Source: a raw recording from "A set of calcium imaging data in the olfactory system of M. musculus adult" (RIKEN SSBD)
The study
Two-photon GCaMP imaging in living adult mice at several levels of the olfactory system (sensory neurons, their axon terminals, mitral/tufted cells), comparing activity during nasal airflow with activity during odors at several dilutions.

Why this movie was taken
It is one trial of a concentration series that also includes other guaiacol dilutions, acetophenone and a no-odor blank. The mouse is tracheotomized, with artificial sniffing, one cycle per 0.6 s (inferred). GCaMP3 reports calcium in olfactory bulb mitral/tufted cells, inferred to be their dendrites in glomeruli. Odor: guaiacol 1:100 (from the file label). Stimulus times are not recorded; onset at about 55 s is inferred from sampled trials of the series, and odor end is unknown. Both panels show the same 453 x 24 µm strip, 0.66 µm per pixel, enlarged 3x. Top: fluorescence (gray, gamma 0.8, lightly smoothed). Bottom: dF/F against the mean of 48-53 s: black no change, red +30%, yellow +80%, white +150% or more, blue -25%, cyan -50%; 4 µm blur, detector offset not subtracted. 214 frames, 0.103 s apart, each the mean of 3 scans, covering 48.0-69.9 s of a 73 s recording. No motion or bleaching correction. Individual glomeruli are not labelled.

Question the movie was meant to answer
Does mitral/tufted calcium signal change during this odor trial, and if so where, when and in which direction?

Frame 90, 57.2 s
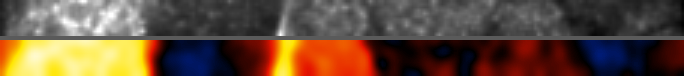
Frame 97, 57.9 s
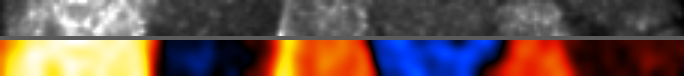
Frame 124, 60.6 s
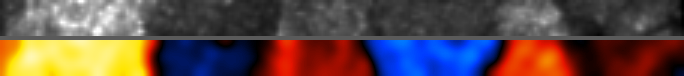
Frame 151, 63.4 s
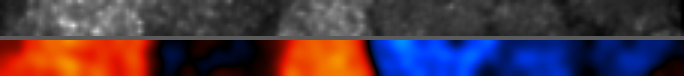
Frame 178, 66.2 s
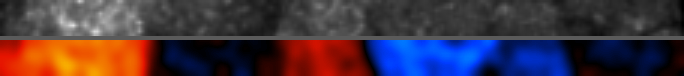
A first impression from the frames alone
Strong excitation flips into a flat silence of about 12 s that ignores the probable odor end. Frames and notes: calcium rises to about 80-90%, collapses after 56.4 s, is about 20% below baseline by 57.9 s, then stays near 26% below until 69.9 s. Sniff swings drop from about 11% to about 1%, and nothing changes at 61-62 s when other tufts reorganize. A constant, rhythmless level looks like a calcium floor, so output may be fully silenced. Per the notes, this tuft also rises in the blank and stays above baseline at 1:900 and 1:2700. Inference: a very sensitive receptor whose sensory neurons enter depolarization block or deep adaptation at 1:100 would explain the response in the blank (residual odor), the collapse, the lost airflow rhythm and the failure to recover. The notes stress lateral inhibition; block or strong presynaptic inhibition of the sensory axons are separate possibilities.

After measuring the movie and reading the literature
Strong odor excites, then silences one glomerulus
In one trial in one mouse, a strong dose of guaiacol first excites the output-cell dendrites of one sensitive glomerulus for about two seconds and then almost abolishes their calcium signal and sniff rhythm for the remaining 12 seconds, beyond the probable end of the odor.

What is untested comes first: there is one trial per dose in one mouse, no second 1:100 trial, and no sensory-axon recording, so the cause cannot be decided.

Each glomerulus of the olfactory bulb collects one receptor type. The mitral/tufted dendrites seen here pulse with every artificial sniff even without odor; the bright central tuft (T4) swings by 11% at 1.67 Hz. With guaiacol 1:100 it rises to +94% at 55.9 s, collapses with a time constant of 0.6 s, crosses baseline at 57.25 s and stays at -26 to -28% from 60 to 69.9 s, its rhythm about twentyfold smaller. At about 61.5 s, the probable odor end, neighbours fall or step up and T4 hardly moves. The observation is confirmed, in 1 of 1 trials. Motion is at most 0.3 um, and other tufts keep or regain the rhythm under the same averaging. ROI averaging could still hide single dendrites out of phase.

The other doses form an ordered series: at 1:2700 T4 stays excited through the odor, dips afterwards and recovers by 69 s; at 1:900 excitation declines and the later dip lasts; the blank gives a small rise and shallow dip with rhythm intact. In acetophenone 1:300 tuft T5 repeats the whole sequence.

Three measurements speak against the first reader's mechanism as sufficient or required. Only 2 of 6 strongly excited tuft-trials flip during odor (plot), and T1, excited more in the same trial, stays excited. Acetophenone takes T4 to an equally rhythmless level without exciting it. T5 in the 1:100 trial loses rhythm only after odor end. Sensory adaptation or block in a sensitive glomerulus remains the favoured reading at about 45%, bulbar inhibition 33%, receptor inhibition or lingering odor 17%. T2, whose rhythm is lost during odor and returns at odor end, shows what stimulus-bound suppression looks like; T4 differs. Full silence is plausible, but the offset is unknown, GCaMP3 is insensitive at low calcium, a small residual rhythm remains, and the floor differs between movies.

The nearest paper opened, PMC8059884, already shows stronger adaptation in the most sensitive glomerulus and weaker sniff coupling at higher dose; non-monotonic dose responses (PMC11908152) and long post-odor suppression (PMC13066794) are also known. Left over is the near loss of airflow rhythm about 8 s past odor end, in 4 of 8 odor tuft-trials of T4 and T5. The probable source paper was not readable and may plot this series. I score a new case of a known kind.

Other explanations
1) Lateral or feed-forward bulbar inhibition (about 33%). For: acetophenone silences T4 without excitation while neighbours T5/T6 are strongly excited; in 1:100 T4 and T2 fall as T1 rises. Against: T4 does not respond when T1 and T5 drop at 61.5 s, whereas T2's rhythm returns then. T1 stays at +0.41 to +0.46, so sustained inhibition is not excluded. Test needed: GABA blockers; cannot be run.
2) Receptor-level inhibition of sensory neurons, or odor lingering in the mucus (about 17%, may combine). For: suppression by acetophenone without excitation and lack of recovery. Against: inhibition alone cannot explain the initial guaiacol excitation. Test needed: sensory-axon imaging; cannot be run.
3) Presynaptic GABA-B/D2 inhibition of axon terminals: part of rival 1, not separable here. PMC8578712 finds MT suppression persists under GABA-B blockade.
4) Motion, focus, bleaching or display artefact (about 3%). Against: tuft-specific, no shift, T2/T6 texture preserved, rhythm kept or regained elsewhere.
5) Sensor floor (a reading of the level and rhythm, not a cause): GCaMP3 is insensitive at low calcium (established knowledge), so a weak sniff input could continue unseen below the floor. T4 and T5 settle on the same level within each movie (1.99-2.00 and 1.72-1.75 x black level), which fits a background floor; the floor differs by about 14% between movies with nearly equal T4 baselines, which speaks against one absolute zero.

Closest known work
PMC8059884 (opened, passages), Moran et al. 2021: nearest. Glutamate input onto MT dendrites becomes highly adapting and less inhalation-coherent at higher concentration, and the most sensitive glomerulus adapts more; suppressed MT calcium goes with suppressed glutamate. Same: dose-dependent adaptation and loss of rhythm. Differs: 4-s odor; in the passages read, no flip below baseline outlasting odor by 8 s. That after-effect on the airflow rhythm is what is left as possibly new.
PMC11908152 (opened, passages): MT glomeruli, mainly high-affinity ones, respond less at the highest dose; modelled by inhibition. Differs: the example responses are smaller but still excited, and stated not to be rapid adaptation.
PMC13066794 (opened, passages): MT glomeruli excited by odor are suppressed after it for many seconds. Same: post-odor suppression as at 1:900/1:2700. Differs: here the flip begins during odor.
PMC8474650 (opened, passages): MT output adapts to repeated pulses more than sensory input; supports a bulbar contribution.
PMC8578712 (opened, passages): MT suppression persists under GABA-B blockade; suppression eliminated by glutamate blockade in the example shown.
PMC6045664 (opened, passages): proposes sodium-channel inactivation limiting receptor-neuron spiking at high dose.
PMC7335155 (opened, passages): antagonism in sensory neurons; cites Inagaki et al. 2020 (not opened).
PMC6666444 (not available): Lecoq 2009, 'Peripheral adaptation codes for high odor concentration in glomeruli', known by title only.

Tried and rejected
Drift, bleaching, duplicated frames and display scaling were examined and rejected as the cause. Airflow failure rejected: other tufts pulse. 'Strong excitation leads to silence' rejected as a rule: 2 of 6 tuft-trials, with T1 a counterexample in the same trial. Depolarization block as a requirement rejected by T4's suppression without excitation in acetophenone. Absolute calcium zero not established. T4's residual rhythm left undecided: phase fits T3 scatter, flat profile does not. Residual odor in the blank (T4 +33% at 55.3-56.4 s) is possible; valve/airflow change or diluent equally so. Not run: per-pixel rhythm phase in T4; trial-to-trial variation at 1:100 (no repeat available).

